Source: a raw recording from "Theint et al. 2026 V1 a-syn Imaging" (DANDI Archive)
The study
The authors inject primary visual cortex (V1) of Thy1-jRGECO1a mice with alpha-synuclein pre-formed fibrils, which seed aggregates like those of Lewy body dementias, or with a control solution. They image the awake mice through a cranial window over the following months and ask how the pathology affects spontaneous and visually evoked neuronal activity.

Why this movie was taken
It is one of many recordings made with a black screen or drifting gratings; this one is spontaneous activity before a black screen, 6 months after injection. The file does not say whether this mouse got fibrils or control. Head-fixed, upper layers of V1, two-photon. jRGECO1a (shown in gray) brightens in neurons and their processes when they fire; it does not report aggregates. Left: fluorescence. Right: rise above baseline (dF/F against each pixel's 30th percentile, black 0% to white +81%), same field; faint flickering grain is photon noise. Pixels 1.1 µm, field about 0.41 mm wide. The clip is 59.6 s from a longer recording, 150 frames 0.4 s apart, each averaging 4 raw frames, so fast events are blurred. Frames were rigidly aligned; motion in depth and bleaching are uncorrected. Not chosen for its content; may be uneventful.

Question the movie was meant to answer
Without a visual stimulus, which parts of the field change in brightness, when, how often, and separately or together?

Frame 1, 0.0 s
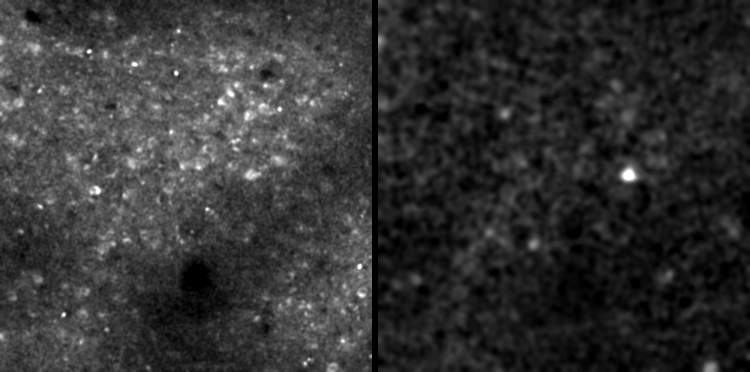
The field is the upper layers of awake mouse visual cortex, where Thy1-driven jRGECO1a labels mainly excitatory pyramidal neurons, embedded in a neuropil of dendrites and axons. When a neuron fires, voltage-gated channels admit calcium, which binds the sensor and brightens it. The signal outlasts the spikes only briefly: in V1 of Thy1-jRGECO1a mice it halves within about 0.11-0.18 s (PMC6181368), so most of it can be gone one frame later. Without patterned visual input, firing is driven by recurrent cortical circuits, thalamic input and arousal, so cells may fire alone or in groups. The study asks whether alpha-synuclein pathology alters this balance, but this animal's treatment is unknown.

At this moment one cell stands out: a soma right of centre saturates the dF/F scale and matches a bright body in the fluorescence. A burst of spikes probably lies behind it, perhaps begun before the clip. A few other cells, including one at the bottom edge, are weaker. The neuropil is mildly raised across the whole field, probably from widespread synaptic and axonal activity. Several ring-like cells, whose nuclei exclude the sensor, and many bright puncta sit near baseline. Those puncta are probably sensor stored in lysosomes, as known for jRGECO1a (PMC4846379, PMC6181368), or lipofuscin. The large dark disc is probably a blood vessel cut across, shading tissue around it.

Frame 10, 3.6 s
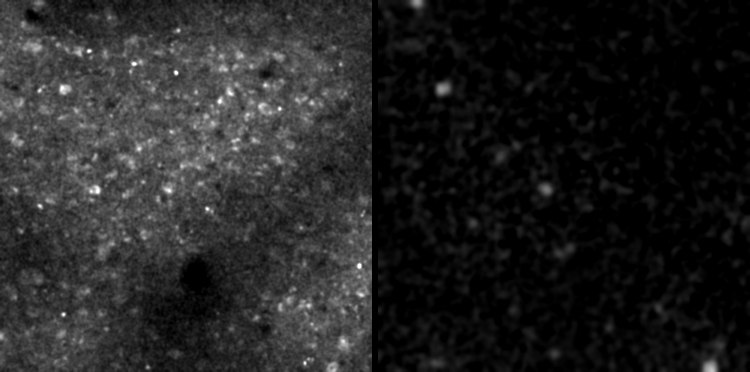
Activity passes from cell to cell in brief, mostly separate transients rather than spreading as a wave. The neuron that saturated the scale at 0.0 s is still strong at 0.4 s, when an upper-right cell also nearly saturates, and both are falling by 0.8 s, as expected when short bursts end and calcium is cleared. A left-edge cell is active from 0.4 to 1.2 s; by then an upper-left cell and one right of the vessel have risen too. All are weak or gone by 1.6 s. A neuron near the centre fires at 2.0 s, and only a few weak cells remain at 2.4 s.

At 3.2 s an upper-left neuron brightens strongly while several cells between it and the vessel rise weakly, perhaps sharing input. By 3.6 s that neuron is already fading, while the central cell, which never quite returned to baseline after 2.0 s, climbs again, suggesting renewed spiking. The bottom-edge cell is active again after a quiet gap.

The diffuse neuropil signal of 0.0 s falls to about a third by 0.8 s, rebounds at 1.2 s and is low by 3.6 s. Shared drive therefore probably waxes and wanes within a second.

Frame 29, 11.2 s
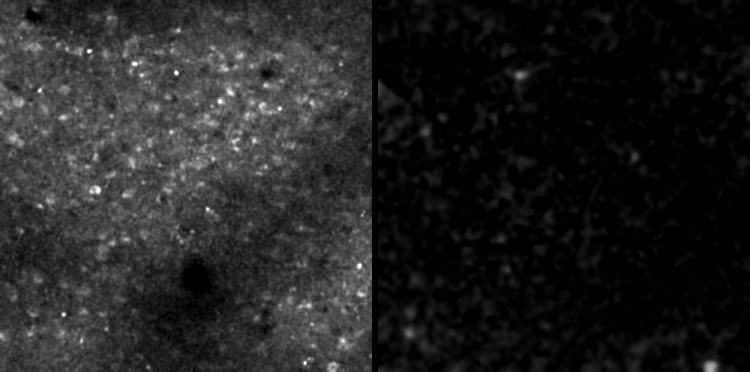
The network keeps firing mainly as scattered cells, and the same few neurons return again and again. The central cell peaks strongly at 4.0 s with several left-sided companions, is up again with the upper-left neuron at 5.6 s, and returns at 8.0 and 8.8 s. The upper-left neuron is at baseline at 4.8 s, peaks at 5.6 s and rises more weakly at 8.4 s. The bottom-edge cell is active again now. Such recurrence suggests that a few neurons are more excitable or more strongly driven than most.

The neuropil is mildly raised across much of the field from 6.4 to 7.2 s, together with several somata near the centre and left, and again at 8.0 to 8.4 s, dropping within one frame each time. Shared synaptic input, perhaps with a change in arousal, probably produces this. At 10.0 s separate cells, including one just above the vessel and one upper-central cell, are active without that background rise. Now an upper cell shows short extensions radiating from its soma, probably proximal dendrites, and a faint thin curved line right of centre may be an active neurite.

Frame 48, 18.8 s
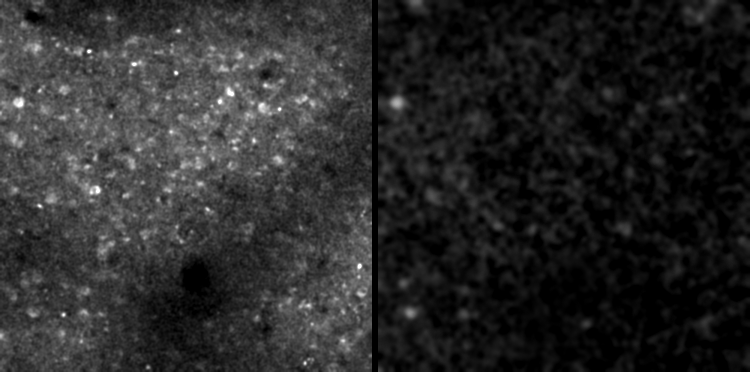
After a lull the network recruits a series of different left-sided and upper-right neurons, with the neuropil switching on and off beneath them. The bottom-edge cell climbs to saturation at 12.0 s and then falls to a weak trace by 12.4 s; its signal built up over about 1.6 s, so it probably fired a sustained burst. At 13.6 s almost nothing exceeds baseline, yet 0.4 s later the neuropil is raised across the field, so the silence is a short gap in shared drive.

A left-sided neuron nears saturation at 14.8 s. At 15.6 s a left-edge cell and two others follow during another neuropil rise, and at 16.0 s an upper-right cell saturates while a left-sided cell is also strong. These mostly fall by 16.8 s, when the neuropil is very low. The central neuron and a few left-sided cells are moderately active at 17.6 s. An upper-left cell near the edge peaks at 18.0 s and is still up at 18.8 s, together with a lower-left cell. Such partial co-activation probably reflects recurrent or common input to varying subsets; chance overlap is possible. The weak diffuse rise now, mainly in the upper and left field, is probably neuropil input.

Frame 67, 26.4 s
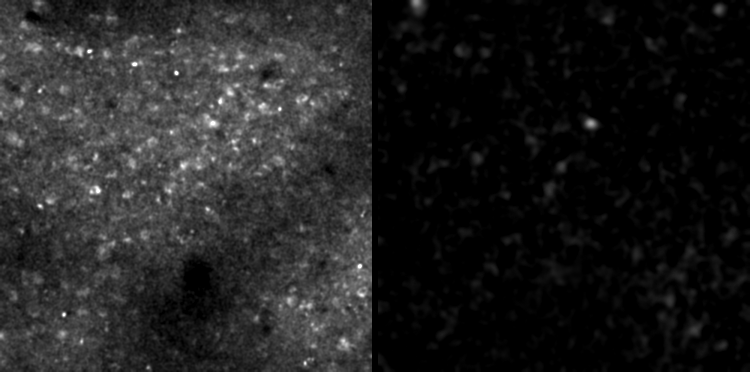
The network goes through a few seconds of pulsed, shifting activity and then falls almost silent. The upper-left cell near the edge drops to near baseline by 20.0 s, while a cell just below it is weakly active. At 20.8 s the neuropil rises and several left-sided to central neurons become active together; some remain up at 21.2 s. By 21.6 s the neuropil has collapsed and one upper-central neuron fires strongly, almost alone. A different, scattered set is up at 22.0 to 22.4 s, mostly in the right half, and three central cells are active at 23.2 to 24.0 s. This order does not form a travelling wave: activity returns from right to centre, and a cell left of the vessel fires with the right-sided group. Different small ensembles probably take turns under a common excitable state.

That common state comes in pulses rather than one slow swell: the neuropil nearly vanishes at 21.6 and 22.8 s, peaks at 23.2 s and is near baseline by 24.4 s. The fast sensor can follow such swings, which probably reflect bouts of shared drive. At 26.4 s the same upper-central neuron as at 21.6 s is bright in both views, again with little neuropil signal, and a top-edge cell is weaker.

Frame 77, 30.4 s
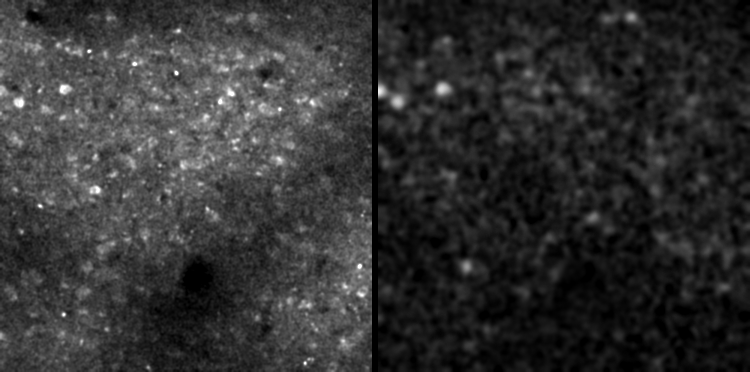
The network stays sparse, with activity handed between different neurons and broken by short silences, then recruits a compact upper-left group. The central neuron and a left-sided cell fire at 26.8 s. By 27.2 s the upper-central neuron has faded and a scattered set is active at the left edge, upper left, right of centre and lower right. By 27.6 s almost the whole field is at baseline, so that set's bursts were probably short. A lower-right neuron then peaks strongly at 29.2 s and is gone by 29.6 s, when the upper-central neuron fires again, once more against quiet neuropil.

The recurrent upper-left neuron starts at 30.0 s, and now two neighbours join it, including the left-edge cell from 27.2 s, with weaker cells elsewhere. Their unequal onsets, within 0.4 s, suggest shared input reaching threshold at different times. The neuropil signal is also raised across much of the field, consistent with broad synaptic drive or arousal.

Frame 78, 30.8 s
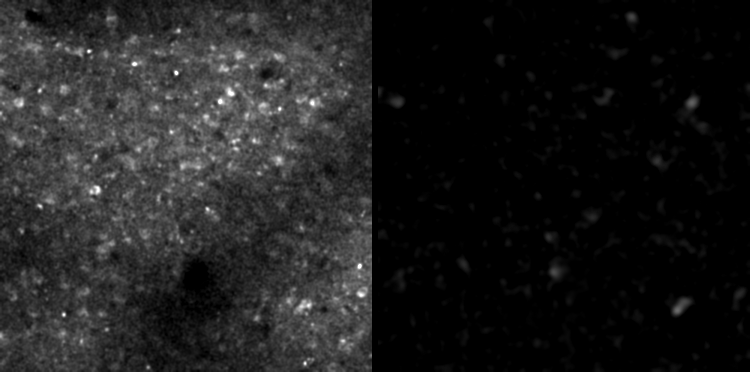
The upper-left group's activation ends abruptly. Of its three neurons, the one nearest the centre returns almost to baseline, and the edge cell and their neighbour keep only faint signals. The neuropil signal collapses across the field in the same 0.4 s. That interval is two to four half-decay times for this sensor in these mice (PMC6181368), so calcium clearance after a brief burst, together with the end of shared synaptic drive, can account for both falls. The unequal residual signals fit different burst timing. The stationary puncta keep their contrast, so a change of depth is not needed to explain the drop.

Against this quiet background an elongated lower-right signal rises, where a neuron peaked at 29.2 s. It matches a pair of brighter bodies in the fluorescence, so one or both neurons are probably starting to fire again. A cell at the upper right is weakly up too.

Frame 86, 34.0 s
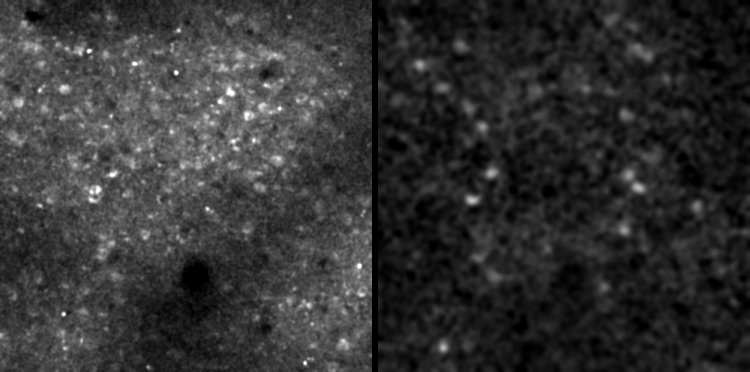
The network goes from near silence to a sustained period of excitability, in which different neurons fire in turn. The lower-right signal is almost gone by 31.2 s, so it was a brief transient rather than the start of a longer burst. The upper-central neuron, seen firing at 26.4 and 29.6 s, is active through 31.2 to 32.0 s while the neuropil stays near baseline. A top-edge cell joins strongly at 32.0 s. From 32.4 s the neuropil rises across the field and more cells join, while the upper-central neuron fades. An upper-left neuron, weak at 32.4 s, saturates the scale at 32.8 s and has nearly gone by 33.2 s, when the top-edge cell peaks again. At 33.6 s a right-central cell, an upper-right cell and one near the right edge are bright. Now these have dimmed, while a neighbour of the right-central cell and several left-sided cells have risen.

Shared synaptic drive or arousal probably raises excitability, while local input selects which cells fire. A left-central neuron, crescent-shaped and lying just below a steady bright ring, stays up from 32.4 s and peaks at 33.2 s, suggesting repeated spiking.

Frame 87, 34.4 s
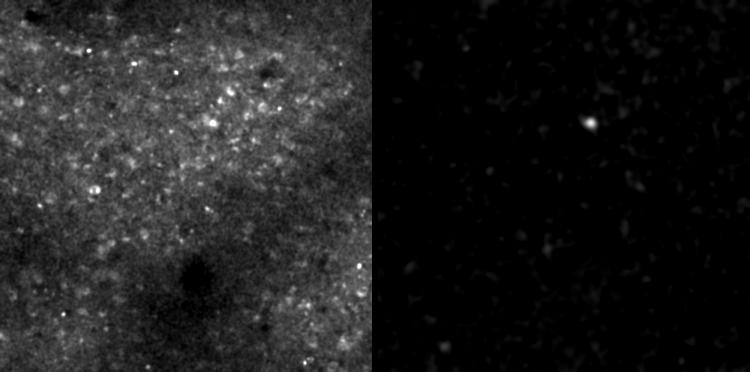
The raised state that began at 32.4 s ends abruptly, and the upper-central neuron fires almost alone. It is at baseline at 34.0 s and bright in both views now, so a burst of spikes probably began within the last 0.4 s. The same neuron fired in earlier lulls, at 21.6, 26.4, 29.6 and 31.2 to 32.0 s, and went quiet when the neuropil rose, so it may be released from inhibition, or selectively driven, when the surrounding network is least active. Its tapered outline may include the start of a dendrite.

The other active cells and the neuropil drop together, leaving only weak traces in the right-central pair and the lower-left cell. Because this sensor loses half its signal in less than 0.2 s (PMC6181368), an end to shared drive followed by calcium clearance can explain so fast a loss. The left-central crescent cell vanishes too, while the bright ring beside it is unchanged, which fits a neuron ceasing to fire better than a shift of the tissue.

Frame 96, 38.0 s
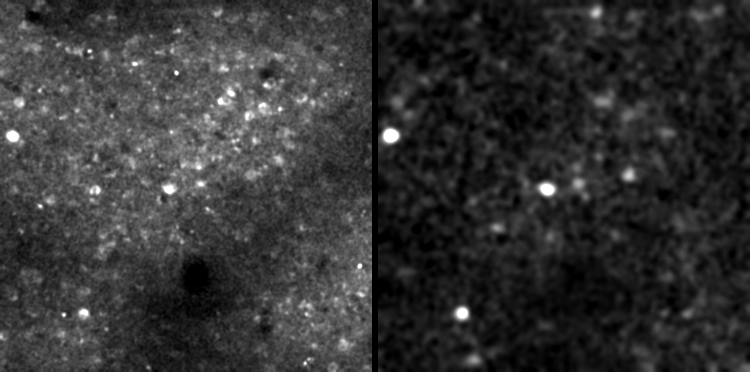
The network leaves a three-second lull and enters a strongly active state in which several widely separated neurons fire nearly together. From 34.4 to 36.8 s the neuropil stays low. The upper-central neuron keeps a moderate signal throughout and peaks again at 36.8 s, while only a few brief transients occur elsewhere: a cell to the right of the vessel at 34.8 s, the lower-right pair at 35.2 s and an upper-right cell at 35.6 s.

As the neuropil begins to rise, a neuron near the centre goes to saturation within 0.4 s at 37.2 s and stays there. The left-edge and lower-left neurons, only weakly up at 37.6 s, saturate by 38.0 s, while an upper-right cell fades and weaker cells join near the centre. Shared drive or arousal probably brings scattered cells to threshold, with bursts starting at different times. The upper-central neuron does the opposite, fading as the background grows. In darkness, about a tenth of excitatory V1 neurons become less active during running (PMC5030095); this cell could be of that kind, but running was not shown here.

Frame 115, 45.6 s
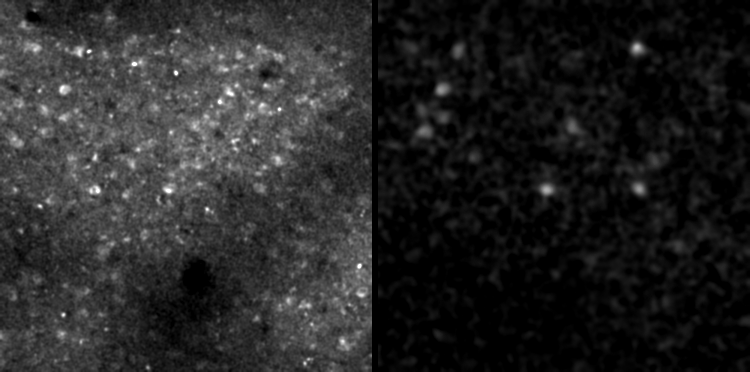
The network's surge dies down slowly, and strong bursts then move between single cells. The lower-left neuron is back at baseline by 39.2 s, while the left-edge and central neurons keep weak signals; that is much longer than the sensor's decay, so they probably continue to spike. An upper-left neuron saturates at 39.2 s and a right-edge neuron at 40.4 to 40.8 s, so strong bursts are staggered between distant cells. The neuropil is highest near 39.2 s and falls to a dip at 41.6 s, when almost no cell is active.

The neuropil then rises again in pulses. The central neuron saturates at 42.4 to 42.8 s, almost alone, and the bright left-central ring flickers at 43.2 s. A neuron left of the vessel saturates at 43.6 to 44.0 s, and a scattered set follows at 44.4 s. A right-central cell peaks at 45.2 s with the central neuron active again. Now both remain up, with the upper-left neuron and several others, while the neuropil has dropped to about a third of its 45.2 s level. Somatic signals that outlast the neuropil suggest local or cell-specific input on top of the shared drive.

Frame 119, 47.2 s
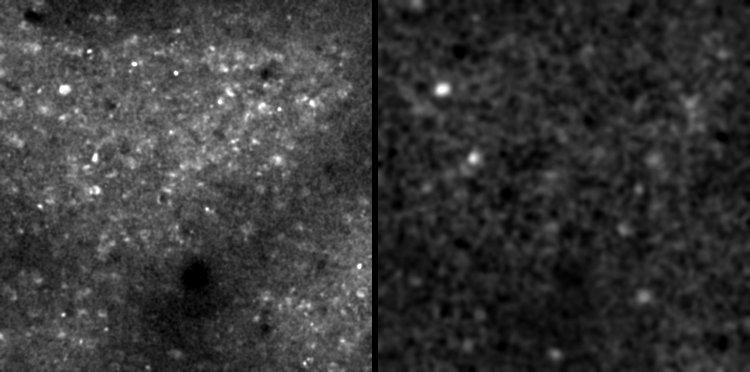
The network falls abruptly into a lull of about 0.8 s, then re-enters an excitable state in which two left-sided neurons fire strongly. By 46.0 s all the scattered cells of 45.6 s have dropped to faint traces, and at 46.4 s only a brief, weak signal from the lower-right pair stands out. This pair has now been active in several lulls. Waning shared drive and the sensor's rapid decay can explain the common drop.

The neuropil rises across the field at 46.8 s and further by 47.2 s. The recurrently active upper-left neuron goes from baseline to near saturation in that last 0.4 s, probably a fresh burst. The left-central neuron is already weakly raised at 46.8 s, so it starts earlier, and shared drive probably lifts both to threshold. A few weaker cells join in the lower field.

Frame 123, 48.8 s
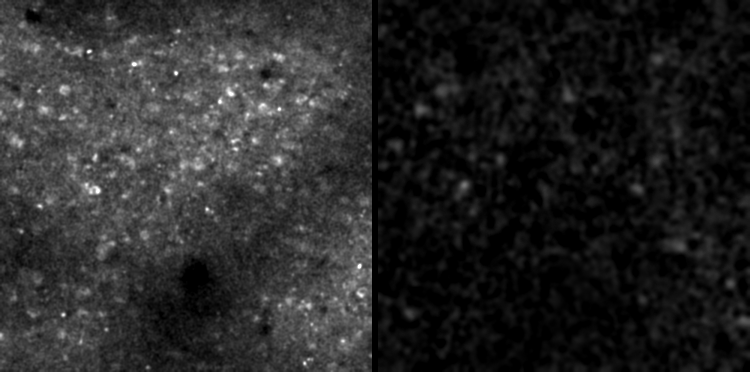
The network's excitable state winds down over about 1.6 s as activity moves between neighbouring neurons. The upper-left neuron stays strongly active at 47.6 s, then dims stepwise to a faint trace by 48.8 s, more slowly than the sensor alone decays, so its firing probably tapers off rather than stopping at once. The left-central neuron drops sooner but keeps a weak signal until 48.4 s. A cell touching it brightens at 47.6 s, together with a left-edge cell and one nearer the centre. Both cells of the touching pair are visible in the fluorescence, so these are probably two neurons firing in turn rather than one moving with the tissue.

Weaker transients follow in other upper-left and upper-right cells at 48.0 s and at the left edge at 48.4 s, while a right-central neuron stays modestly raised, perhaps spiking repeatedly. The neuropil falls by degrees to about a third of its 47.2 s level, which fits waning shared drive. A weak signal beside the left-central ring also appears, at the site of a neighbouring cell seen active before, so it may be a small transient.

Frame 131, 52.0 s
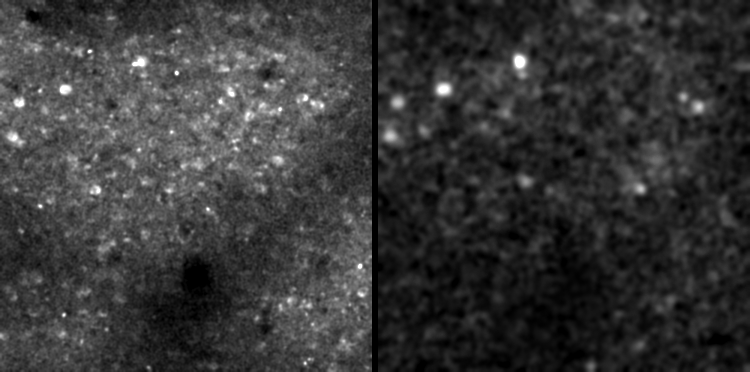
The network passes through a lull with little activity, then recruits a distributed set of neurons, strongest at the upper left. At 49.6 s, with the neuropil near baseline, the upper-central neuron fires, as it did in earlier lulls. At 50.0 s the recurrent upper-left neuron is active with only one clear companion, at the upper right, and the neuropil is still low, so its input there is probably cell-specific. The neuropil then pulses: it rises through 50.4 to a peak at 50.8 s with many weak cells, collapses at 51.2 s, and rises again from 51.6 s.

By 51.6 s a neuron at the top edge is near saturation, while a left-edge neuron and an upper-right pair are already raised. Within the next 0.4 s the upper-left neuron saturates, together with an upper cell farther right, and a second left-edge neuron joins, while the top-edge neuron drops out. These staggered onsets and offsets suggest that shared drive brings cells to threshold at different moments. Bright somata stand out in the fluorescence and stay in place, favouring real calcium entry.

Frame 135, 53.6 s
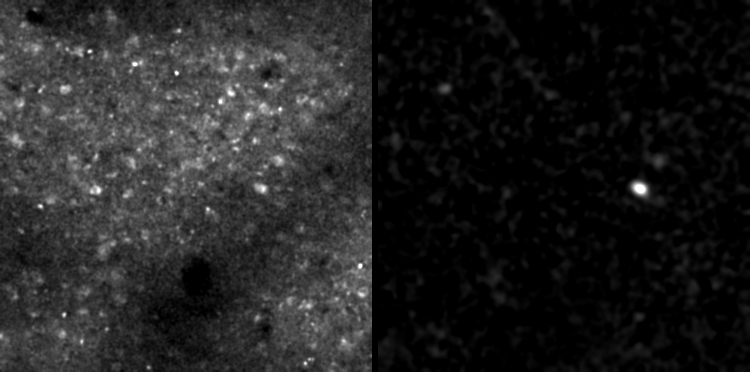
The network's distributed activation breaks up over about 1.6 s, and one right-central neuron then fires almost alone. The decline is staggered: the upper-left neuron is already dimming at 52.4 s, while the upper cell stays saturated and a left-sided neuron, faint at 52.0 s, brightens beside a now double left-edge signal, probably two adjacent cells. By 52.8 s the upper cell is falling but still clearly up, most of the others are weak, and a different central cell rises briefly; the upper cell is faint by 53.2 s. A thin curved line near the upper cell at 52.4 s may be an active neurite, but it does not clearly join the soma.

The right-central neuron, weakly raised at 52.0 s and quiet afterwards, saturates at 53.2 s and remains saturated now. With so fast a sensor its burst has probably continued. It also peaked at 45.2 s, stays in place and is bright in the fluorescence, favouring real firing. The neuropil collapses between 53.2 and 53.6 s while this neuron stays bright, which fits waning shared drive with continuing cell-specific input.

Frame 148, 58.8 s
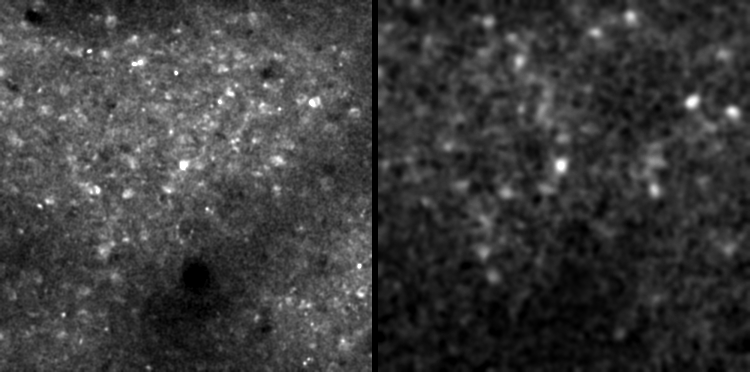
The network alternates shared activity with strong firing in a few cells, and ends the interval with many scattered cells recruited together. The right-central neuron falls from saturation to baseline by 54.4 s, which fits the end of its burst, and the upper-central neuron is up in that lull. At 55.2 s two right-edge neurons saturate during a moderate neuropil rise; both stand out in the fluorescence, one as a ring, which favours real calcium entry. A left-edge neuron is strong at 55.6 s, and by 56.0 s all three are silent. At 56.4 s an upper neuron and a lower-left neuron saturate together, far apart and with little neuropil signal; the upper one is still bright at 56.8 s. At 57.2 s the field is at its quietest. Single cells at the lower left and the lower right, the latter in the recurrent pair, fire at 57.6 s.

The central neuron, a left-central cell and the top-edge cell rise at 58.0 s, and the upper-central neuron at 58.4 s. Now the neuropil is raised more than at any other moment so far, and a different central neuron and two upper-right cells fire strongly. A neighbour of the right-central neuron, rather than that neuron itself, is also active. Shared drive or arousal probably recruits these varying sets. The upper-central neuron is silent again in this surge, in keeping with its preference for quiet periods.

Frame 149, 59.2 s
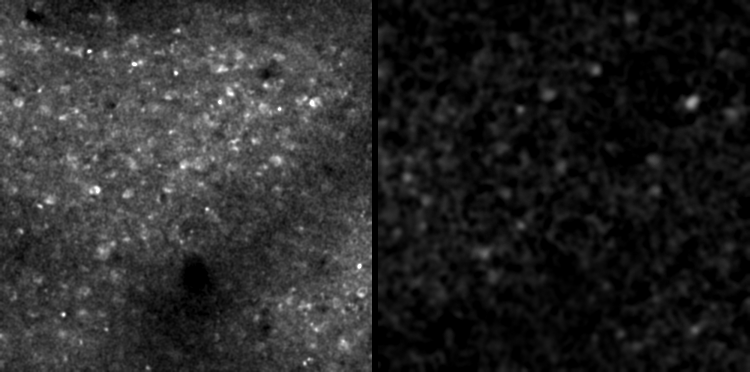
The network's shared activation collapses within 0.4 s, leaving one upper-right neuron clearly active. That cell is dimmer than at 58.8 s but remains bright in the fluorescence, so its burst probably lasted longer than the others. Its partner nearer the right edge drops to a faint trace, and the central neuron falls from strong to weak. The right-central cell and the scattered weaker ones fade as well, and no cell clearly starts a new burst.

The neuropil falls to about a third across the whole field at the same moment. With a half-decay of about 0.11-0.18 s in these mice (PMC6181368), such a fall within one frame fits an end to shared drive followed by calcium clearance. The stationary puncta show no matching loss of contrast, so movement in depth is not needed to explain it, although a small shift cannot be excluded. The unequal fading of the upper-right pair supports some cell-specific firing on top of the shared surge.

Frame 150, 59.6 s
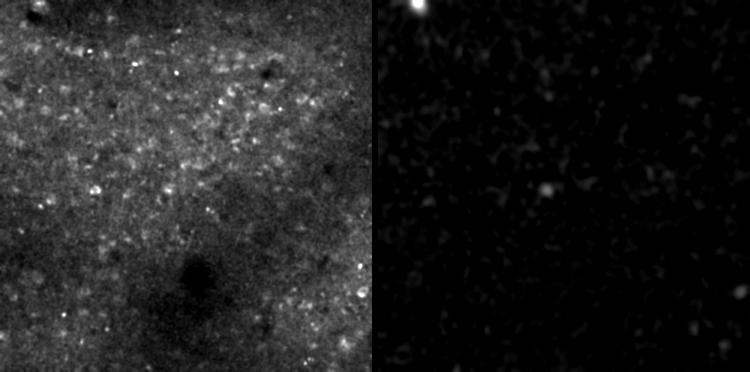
The network falls further into quiet as the clip ends, while a different, sparse set of cells becomes active. The upper-right neuron drops from clearly bright to a faint trace and dims in the fluorescence, consistent with the end of its burst and calcium clearance. The weak scattered signals and remaining neuropil elevation also fade, probably reflecting waning shared drive.

Against this silence, the recurrent central neuron rises modestly and brightens in the fluorescence, and a ring-shaped right-edge cell is weakly up, suggesting cell-specific input rather than a common surge. The upper-left top-edge cell saturates from baseline within 0.4 s. It has fired repeatedly before, both with raised neuropil, as at 33.2 s, and with low neuropil, as at 32.0 s, while the tissue beside it stays unchanged. A neuron starting a burst is therefore more likely than tissue entering the field, although the cell is cut by the edge and cannot be seen whole.

